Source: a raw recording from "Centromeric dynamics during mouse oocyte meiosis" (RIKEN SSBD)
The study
The collection contains confocal time-lapses of mouse oocytes in meiosis, made to follow SUMO, PIAS ligases, Sgo2 and PP2A at centromeres, and centromeric cohesion.

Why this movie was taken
It is one of several similar recordings of oocytes expressing Sgo2-SunTag. Left: green is Sgo2-SunTag, magenta is H2B-mCherry (chromosomes), in a maximum projection of 10 planes 2.5 µm apart. Right: transmitted light, middle plane only, so the panels do not cover the same depth. Field 30 µm, 0.085 µm per pixel; 141 frames about 2.1 min apart, 0 to 293.9 min from the start of the file. No treatment or genotype is stated, and the meiotic stage at the first frame is not recorded. Objects at different depths overlap in the projection. Images are smoothed, gamma 0.8, with one fixed contrast per channel, so weak green may be mostly background; bleaching is uncorrected. Fourteen frames are missing and black. Jumps of the whole field are probably microscope re-centring.
Question the movie was meant to answer (inferred from the record): where is Sgo2 relative to the chromosomes, and does its signal change over time as the oocyte goes through meiosis?

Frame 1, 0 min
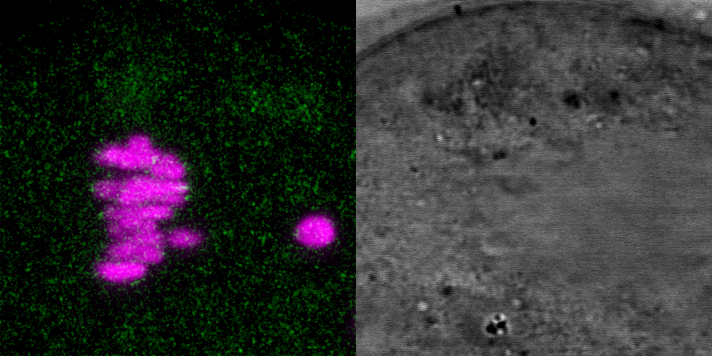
The mouse oocyte has to separate homologous chromosomes in meiosis I while keeping sister chromatids joined for meiosis II. Cohesin holds each bivalent together; at anaphase I, separase cuts the cohesin subunit Rec8 along the arms. From other work, Sgo2 recruits PP2A to centromeres, keeping Rec8 there dephosphorylated and resistant to cleavage. The movie asks where tagged Sgo2 sits relative to H2B-marked chromosomes, and whether it is lost or redistributed as meiosis proceeds.

The oocyte now looks to be in late prometaphase I or near metaphase I. Most chromosomes are gathered in a plate, many as thick bodies lying side by side across it, as bivalents do when their homologous centromeres are pulled toward opposite poles. Alignment appears incomplete: one body projects from the plate, and a compact one lies about 15 µm away, perhaps an uncongressed bivalent near a pole. A smooth, granule-poor zone beside the plate probably belongs to the spindle, which excludes organelles.

Sgo2-SunTag is barely above the cytoplasmic speckle. A few small foci lie at the plate's pole-facing edges, where bivalent centromeres would be expected, but others overlie chromatin, and without a centromere marker this is only suggestive.

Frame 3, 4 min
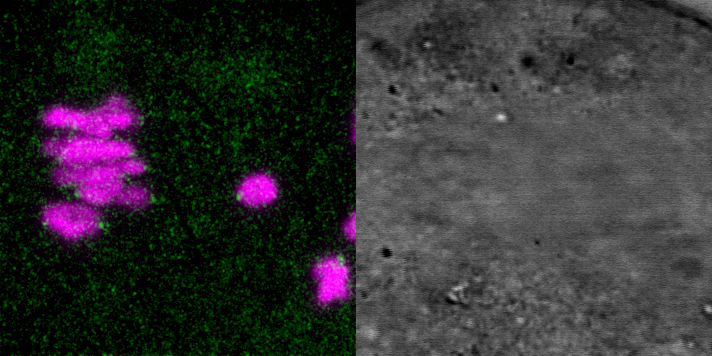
The oocyte still has not gathered its chromosomes into one plate, and the misalignment is greater than I suggested: recentring brings in three more H2B bodies, at least 20 µm from the plate, besides the isolated one. They were not seen moving there. They may be uncongressed bivalents near or beyond a pole, or another chromosome group lying mostly outside the field, so late prometaphase is now less secure.

Within the plate, bivalents shift among themselves over minutes. The projecting body now abuts its neighbours and their parallel bodies are easier to distinguish, probably as microtubule pulling adjusts their positions. The isolated chromosome keeps its roughly 14 µm distance, so it shows no clear congression.

Small Sgo2 foci now lie at the tips of several plate chromosomes and on the isolated and two-lobed bodies. This strengthens a centromeric reading, although the isolated chromosome's focus is on its far side at 2 min and its plate-facing side at 4 min. Rotation or intermittent detection of two centromeres could explain that; these weak foci do not show Sgo2 accumulating.

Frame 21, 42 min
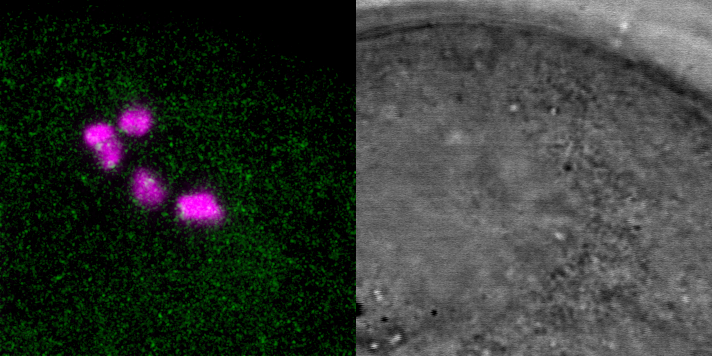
The oocyte brings one stray chromosome toward its plate while several others stay out. The isolated chromosome lies about 9 to 11 µm from the nearest plate tip until 13 min, closes to about 8 µm by 15 min and to between 5 and 6 µm by 17 min, with its Sgo2 focus on the leading, plate-facing end, as expected of congression led by a captured centromere. Over the same time it draws away from the distant group. It then leaves the field, so its arrival is not seen, and the microscope now follows the distant group.

That group is small, about four or five bodies, too few for a complete segregated set of 20 and not evidence of anaphase. These compact bodies may be uncongressed bivalents clustered at or beyond a pole, or univalents that have lost their partner; shape alone cannot decide. At 10 to 17 min they form a row across the plate-to-group axis, which tightens slightly and tilts toward the cortical contour by 42 min. Microtubules probably reposition them, but rotation of the whole oocyte could contribute.

Sgo2 remains in sparse foci. At 17 min one chromosome carries a pair about 1 µm apart on its plate-facing side, possibly sister centromeres, with the centromeric end toward the spindle. The foci vary in brightness and visibility, with no sustained gain or loss.

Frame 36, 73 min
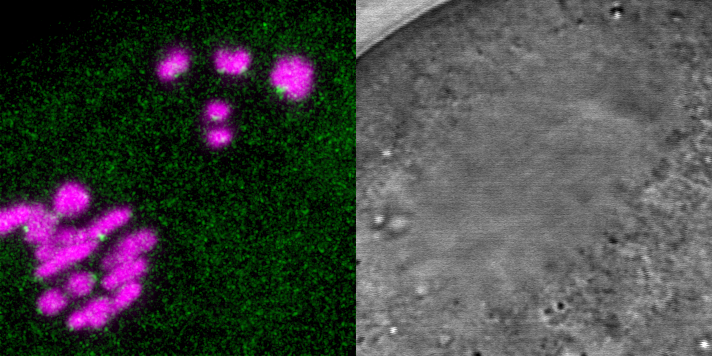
The oocyte is still in meiosis I with its misalignment only partly corrected. When the plate returns to view by 73 min, it still holds long, closely packed bodies and shows no two separating sets, so nothing suggests anaphase. The chromosome that had been closing on the plate is no longer seen apart from it, so it has probably joined. The long axes of the plate bivalents run some 20 to 25° off the direction of the outlying group. That group lies at the far end of the granule-poor zone, so it is probably near a spindle pole, perhaps off the spindle axis.

The outlying row, which had been tightening, now loosens. Between about 52 and 67 min the two-lobed body moves from roughly 3 to 7 µm from its nearest neighbour, on the plate-facing side. This could be attempted congression, but it gets no closer to the plate from 63 to 73 min. Its lobes resolve as two bodies at 73 min, each with an Sgo2 focus: possibly a stretched bivalent, a rotated one, or separated partners.

Sgo2 foci on the other outliers repeatedly lie on plate-facing edges, consistent with centromeres pulled toward the near pole. They flicker without sustained gain or loss.

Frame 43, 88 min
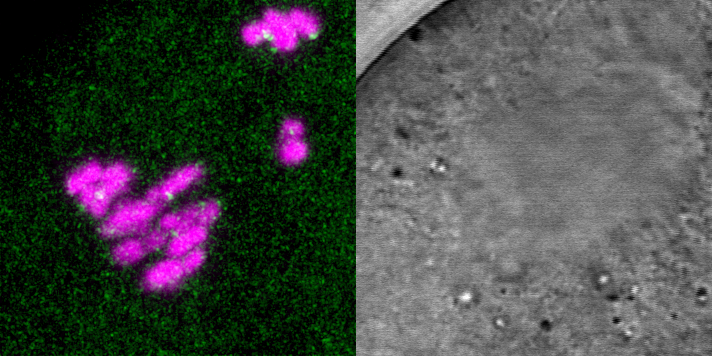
The oocyte is still in meiosis I, and at least one stray chromosome may now be congressing. The two-lobed body holds about 10 to 11 µm from the nearest plate tip until 84 min, then closes to about 8 µm by 86 to 88 min, while the plate and outlying group stay about 20 µm apart. Microtubule-based transport could explain this, but the body dims from 78 to 86 min, probably near the edge of the imaged depth, so part of the approach may be depth movement. Its lobes stay together, favouring a connected bivalent over separated partners. It lies closer to the direction of the plate bivalents' long axes than the other strays do, where spindle microtubules may reach it more easily.

The other outliers gather into a compact cluster by 88 min, reversing their loosening without joining the plate.

No bivalents visibly separate. Sgo2 foci recur on the plate and along the cluster's plate-facing side, still intermittent, with no sustained change.

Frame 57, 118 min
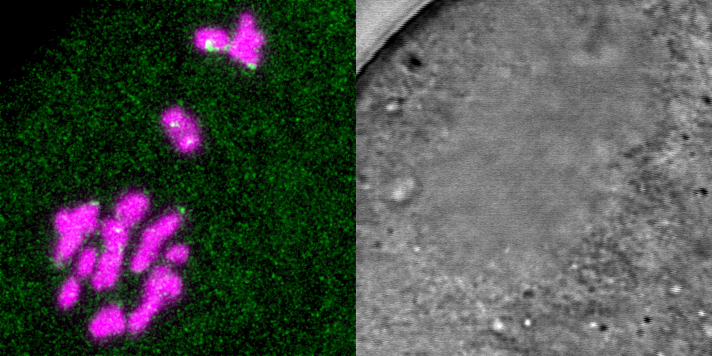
The oocyte stays in meiosis I, and the stray bivalent's apparent congression was not sustained. The two-lobed body closes from about 8 to 4 µm from the nearest plate tip by 92 to 99 min, then lies 6 to 7 µm away by 107 to 118 min. Unstable microtubule attachments could cause such back-and-forth movement, though depth shifts may contribute. Its lobes draw apart until only faintly linked at 103 to 107 min, then close up again. By 118 min an Sgo2 focus marks each lobe, as expected of a bivalent with homologous centromeres at opposite ends.

One outlier likewise moves about 3 to 6 µm from its cluster and returns, repeatedly carrying some of the clearest Sgo2 foci. The cluster itself stays about 20 µm from the plate.

The plate's long axes turn by roughly 20° or more toward the outliers, exceeding the plate-to-cluster axis's turn; spindle reorientation is likelier than whole-oocyte rotation. Gaps open between bivalents, but no two sets separate. Sgo2 marks a few outlier-facing tips, without sustained gain or loss.

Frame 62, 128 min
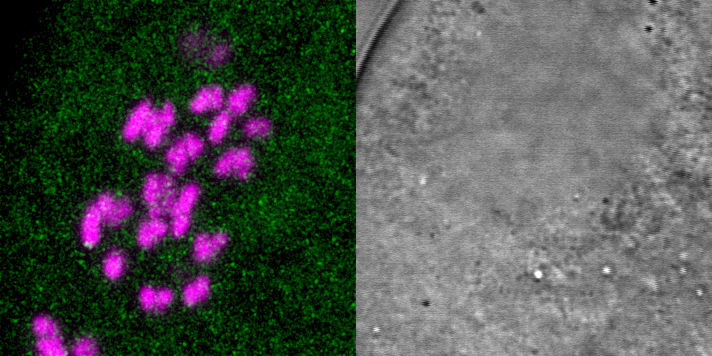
The oocyte enters anaphase I despite its stray chromosomes. Until 124 min its bivalents are stretched but still one array. By 126 min many divide into shorter bodies, and by 128 min chromosomes draw toward opposite poles, lengthening the array from about 14 to 19 µm. Separase has probably cut arm Rec8, releasing homologues to spindle forces. Separation is uneven: several chromosomes remain mid-spindle, perhaps still linked or lagging.

In other mouse oocytes a few misaligned bivalents do not block meiosis I, because several unattached kinetochores seem needed to hold the checkpoint (PMC3898714), which would explain this onset. The stray bivalent dims by 126 min, probably near the edge of the imaged depth, so its own separation is uncertain. Bodies beyond the opposite side enter view at 128 min, probably through recentring; their origin is unclear. Several segregating bodies look two-lobed, as sister chromatids joined at centromeres would.

Sgo2 foci thin out as the homologues part: their density on the chromosomes falls by about half between 124 and 126 min and stays low at 128 min, with one left at a pole-facing tip. The cytoplasmic signal does not change, so dimming of the whole field does not explain it. Sgo2 is probably starting to leave centromeres, although outliers with some of the brightest foci also leave view.

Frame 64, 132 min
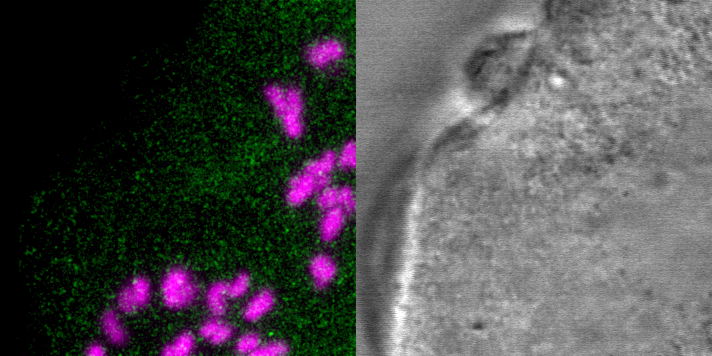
The oocyte completes much of its homologue separation within about two minutes and probably begins to cleave. By 130 min two main chromosome groups lie with their centres about 14 µm apart, roughly 4 µm further than at 128 min, and the array lengthens from 19 to about 24 µm. Each group keeps much of its internal spacing while moving apart, so spindle elongation probably contributes alongside poleward pulling. One body between them may be lagging. The stray bodies beyond one group now lie some 3 to 4 µm closer to it, suggesting that group is moving toward a pole near them.

The cell margin beside the spindle, smooth and convex until 128 min, is ruffled and notched at 130 min and bends inward beside the separating sets at 132 min. This is probably the furrow that will cut off the first polar body, though refocusing could exaggerate it. The small surface bulge next to it contains no visible H2B, so it is not a polar body that has received chromosomes. A large jump of the field at 132 min cuts off both groups, so their wider spread is not measured movement.

Sgo2 foci stay at roughly half their density before anaphase or a little more, one of them near a chromosome tip, so the drop that came with separation is not reversed.

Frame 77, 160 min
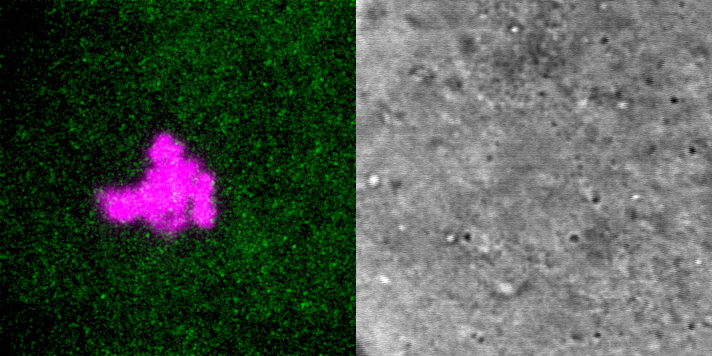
The oocyte finishes pulling its chromosome sets apart and enters a telophase I-like state, with one set gathering into a compact mass. Matched chromosomes in the two sets move from about 12 µm apart at 132 min to 16 µm at 136 min and roughly 19 µm at 141 min, probably with the spindle still elongating. The set that stays in view shrinks from about 18 µm across at 136 min to some 10 µm by 160 min, assuming the same set is followed across recentring. Outlying bodies, perhaps including former strays, draw in. Poleward focusing of microtubules and chromosome adhesion could both contribute. The mass shows no sign of decondensing, as expected between the meiotic divisions.

The margin stays bent inward toward the gap between the sets at 134 to 136 min, and a dark contour lies beside the followed set, on the side facing the other one, at 147 to 149 min. This is probably the cleft of a forming polar body, with the followed set on the oocyte side, but no complete polar body is seen.

Sgo2 foci on the chromosomes fall to the level of cytoplasmic speckle by 134 to 136 min, while individual chromosomes can still be told apart, so crowding does not explain it. In other mouse oocytes most Sgo2 leaves pericentromeric chromatin at meiosis I exit (PMC12436617), and this reporter behaves accordingly. Both signals dim at about 145 to 155 min, probably from depth, so how little Sgo2 remains then cannot be judged; at 160 min the mass still shows no distinct foci.

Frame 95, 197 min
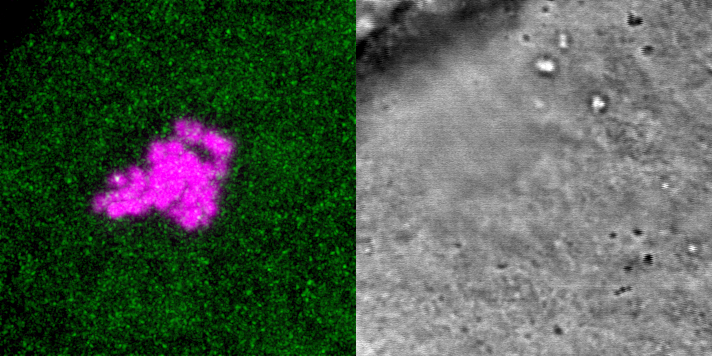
The oocyte keeps its chromosomes condensed after meiosis I, then begins to rearrange them, probably as microtubules of a meiosis II spindle engage them. The set stays a compact wedge about 10 to 11 µm across until 178 min. By 191 to 197 min it spreads to roughly 12 to 13 µm, a gap widens inside it, and short peripheral bodies can be told apart again. This looks like a passage toward prometaphase II without an interphase nucleus, although rotation of the mass could also expose gaps.

From 166 min a smooth, granule-poor zone is in view between the set and the oocyte margin, where spindle microtubules may exclude organelles. The dark structure beyond the margin could be a polar body or cleft, but it entered view by recentring and shows no H2B.

Sgo2 has not measurably returned. One spot appears on a peripheral chromosome at 197 min but not at 195 min, and bright spots on the set are no denser than in the surrounding cytoplasm, so this single flash is not evidence of Sgo2 at a centromere.

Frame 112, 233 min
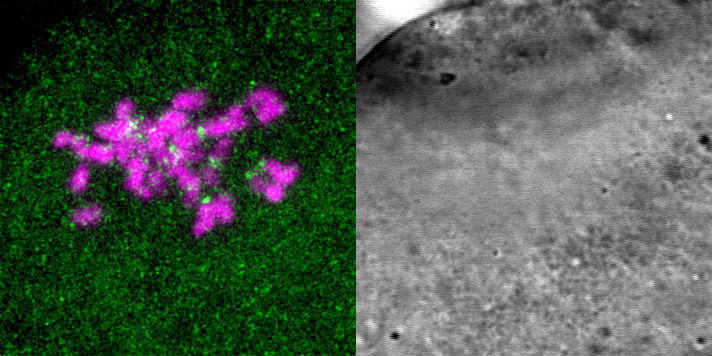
The oocyte moves into a prometaphase II-like state, loosening its compact set into individual chromosomes. The set widens from about 13 to 18 µm by 210 min, then more slowly to 21 µm, and gaps open throughout. A peripheral body detaches by 210 min and others follow by 233 min. Microtubules of a forming meiosis II spindle probably pull on them, along with reduced chromosome adhesion. No plate has formed. The broad cytoplasm around the set suggests it stayed in the oocyte rather than a polar body.

Sgo2 returns to the chromosomes. Until 206 min the set carries no more bright spots than the cytoplasm; from 210 min it carries two to three times as many and by 231 to 233 min about four times, while the cytoplasmic signal stays flat. On detached bodies the foci sit at the inward-facing end, with lobes splayed outward, as expected of sister chromatids held at their centromeres. Renewed loading at centromeres is therefore more likely than growing reporter supply alone, although the loosening of the chromatin may help the foci show. In other mouse oocytes Sgo2 is recruited again at high levels as meiosis II proceeds (PMC12436617). PP2A recruitment is not shown here.

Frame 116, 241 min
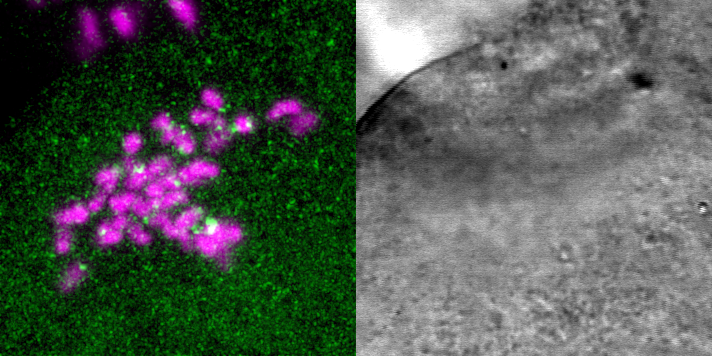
The oocyte remains in a prometaphase II-like state, its chromosomes still moving individually. Two detached clusters about 6 µm apart at 233 min meet by 235 min and stay together, while short bodies peel away on the margin-facing side by 239 to 241 min. The set spreads from about 21 to 25 µm with no plate forming. Unstable microtubule attachments probably drive this; some short bodies could be separated chromatids, but dyads seen end-on would look similar.

Sgo2 persists in discrete foci, several of them paired as sister centromeres might be. They are brightest on the inward side of the merged cluster at 239 to 241 min, where several centromeres probably converge or overlap, so this need not mean more Sgo2 per centromere.

At least three H2B bodies enter view through field drift, near or beyond the oocyte margin. They may be polar body chromosomes, which would support this set having stayed in the oocyte, but no separating membrane is resolved. They show no clear Sgo2.

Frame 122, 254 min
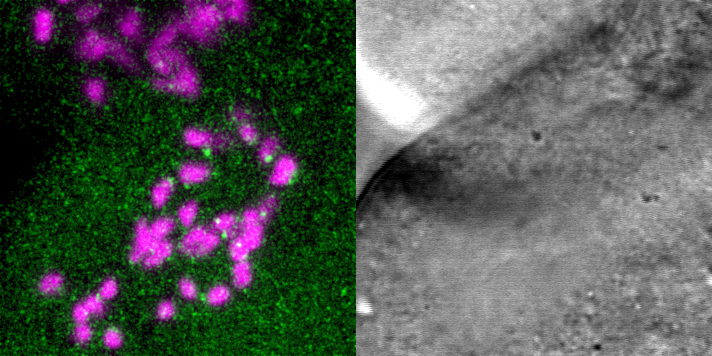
The oocyte's chromosomes lose their common array and scatter instead of congressing. The dense core still present at 244 min has broken up by 254 min, with a small group now some 6 µm from its neighbours and chromosome-free gaps inside the set, although the overall span hardly grows. The ten minutes of breakup are unrecorded.

I count roughly 25 to 30 bodies, many of them short single ovals, where a balanced set would hold 20 dyads. Isolated bodies cover about 3 µm² in projection, close to half of the segregating dyads of anaphase I. Some are therefore probably sister chromatids that lost centromeric cohesion, which makes prometaphase II less secure. Tighter compaction, dyad lobes counted separately, overlap or missegregation in meiosis I could also contribute.

The brightest Sgo2 focus resolves into two by 244 min, supporting overlapping centromeres. At 254 min Sgo2 remains on some ovals, often at one end, but fewer foci are clear.

Drift brings in more of the other H2B set, around and beyond an oblique boundary between cells. This strengthens its reading as polar body chromosomes and updates my note that no membrane was resolved.

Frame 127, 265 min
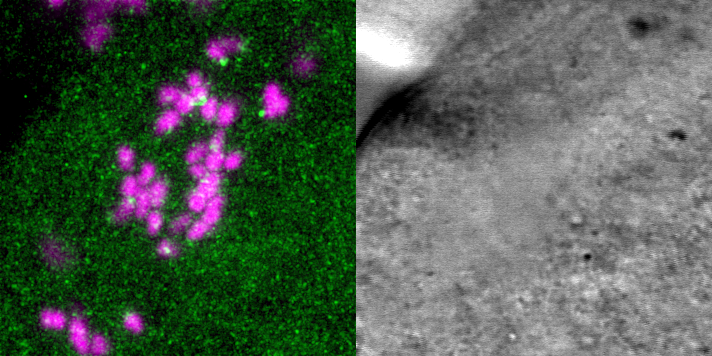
The oocyte regathers part of its scattered chromosome set, so the breakup I described at 254 min was at least partly reversible. By 258 to 260 min most bodies form an elongated array about 10 µm across, overlapping a granule-poor zone, probably because spindle microtubules draw them together. No stable plate follows. By 265 min gaps divide the array into a cluster and two columns, too irregular to be evidence of anaphase II. Another small group stays well apart.

One chromosome remains 4 to 5 µm outside the array but turns: its Sgo2 focus moves from the outward side at 258 min to the array-facing edge by 262 to 265 min, where it protrudes slightly from the chromatin. Microtubules probably capture and pull its centromere, though no congression follows yet.

Sgo2 foci are again clear, including a merged patch among several chromosomes in the cluster at 262 to 265 min, as converging centromeres would give. Sgo2 thus persists, but whether the short ovals are dyads or chromatids stays open.

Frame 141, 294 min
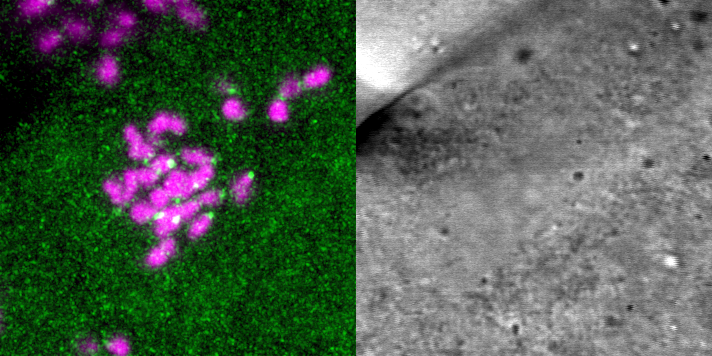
The oocyte regroups its chromosomes again without reaching a metaphase II plate by the last frame. The two columns meet by 275 min and stay together as an irregular mass about 12 to 13 µm across, so spindle microtubules probably draw bodies inward, but not stably. The chromosome I described as turning its Sgo2 focus toward the array closes from about 4 µm to contact or overlap by 283 min, as a captured centromere being pulled in would. Meanwhile others drift out: bodies shed after 275 min lie some 10 to 14 µm from the mass by 290 min, and several stay apart at 294 min.

Sgo2 persists to the end, in bright foci within the mass and at the tips of several single bodies, as expected for centromeres of telocentric mouse chromosomes. At 294 min several of these tips face the same side, perhaps toward a pole. No anaphase II is seen. Sgo2's persistence does not show that sister cohesion is intact: single-tipped bodies could be chromatids or dyads with closely aligned arms.

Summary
Mouse oocytes separate homologues in meiosis I by cleaving arm cohesin. From other work, Sgo2 recruits PP2A to protect centromeric cohesin, keeping sister chromatids together for meiosis II. This oocyte begins with bivalents gathered in a plate and several stray chromosomes. One stray closes on the plate from 13 to 17 min, its Sgo2 focus leading, and probably joins it; the others remain unaligned for two hours. One stray bivalent approaches the plate at 86 to 99 min and then retreats. Despite the strays, anaphase I starts at 126 to 128 min, the cell margin folds inward beside the spindle from 130 min, probably as a furrow, and matched chromosomes in the two sets are about 19 µm apart by 141 min. One set compacts by 160 min and stays condensed. From 191 min it loosens, and by 210 to 233 min it resolves into individual chromosomes, probably as meiosis II microtubules engage them. It scatters by 254 min and partly regathers, but reaches no metaphase II plate by 294 min. The other set probably lies in a polar body. Sgo2 foci are sparse in meiosis I, drop as homologues part, are not discernible on the compact mass, and return from 210 min to the end.

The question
The movie answers much of this. Sgo2 forms small foci at chromosome ends, consistent with the centromeres of telocentric mouse chromosomes, although no centromere marker confirms this. In meiosis I the foci are weak but steady in number on the plate and outliers (to 124 min). Their density halves between 124 and 126 min, with cytoplasmic signal unchanged, and reaches the level of cytoplasmic speckle by 134 to 136 min. None rises above that level again until 210 min, when foci return to two to three times the cytoplasmic density while the cytoplasm stays flat. Two sibling recordings lose their foci at anaphase I in the same way. This matches other work, in which most Sgo2 leaves pericentromeric chromatin at meiosis I exit and is recruited again toward metaphase II (PMC12436617). A residue below detection could remain in between, and whether Sgo2 protects cohesin here is not shown.

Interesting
1. The oocyte enters anaphase I with unaligned chromosomes (88 to 128 min). A few strays may not hold the spindle checkpoint, as in other mouse oocytes (PMC3898714). I am confident of the misalignment, less so of its cause. Imaging Mad2, kinetochores and securin would show whether the checkpoint was satisfied, and a chromosome count afterwards would test for aneuploidy.

2. The meiosis II set scatters and regroups without a stable plate, with roughly 25 to 30 bodies at 254 min, about half the projected size of anaphase I dyads. Some sisters have probably separated early; tighter compaction, an unstable spindle or a recording that ended too soon could also contribute. One sibling (L22) shows similar single rods, another (L10) keeps V-shaped dyads, but no genotype or treatment is stated. Confidence in premature separation is moderate. Kinetochore counts on spreads, with Rec8 and tubulin staining, would test it.

3. Sgo2 foci vanish at anaphase I and return about 75 min later, brighter than before. The return comes while the cytoplasmic signal is flat, so renewed loading is likelier than rising reporter alone, though looser chromatin may help the foci show. I am confident of the drop and return, unsure of the mechanism. Photobleaching the foci, blocking synthesis after anaphase I, and staining endogenous Sgo2 would test this.

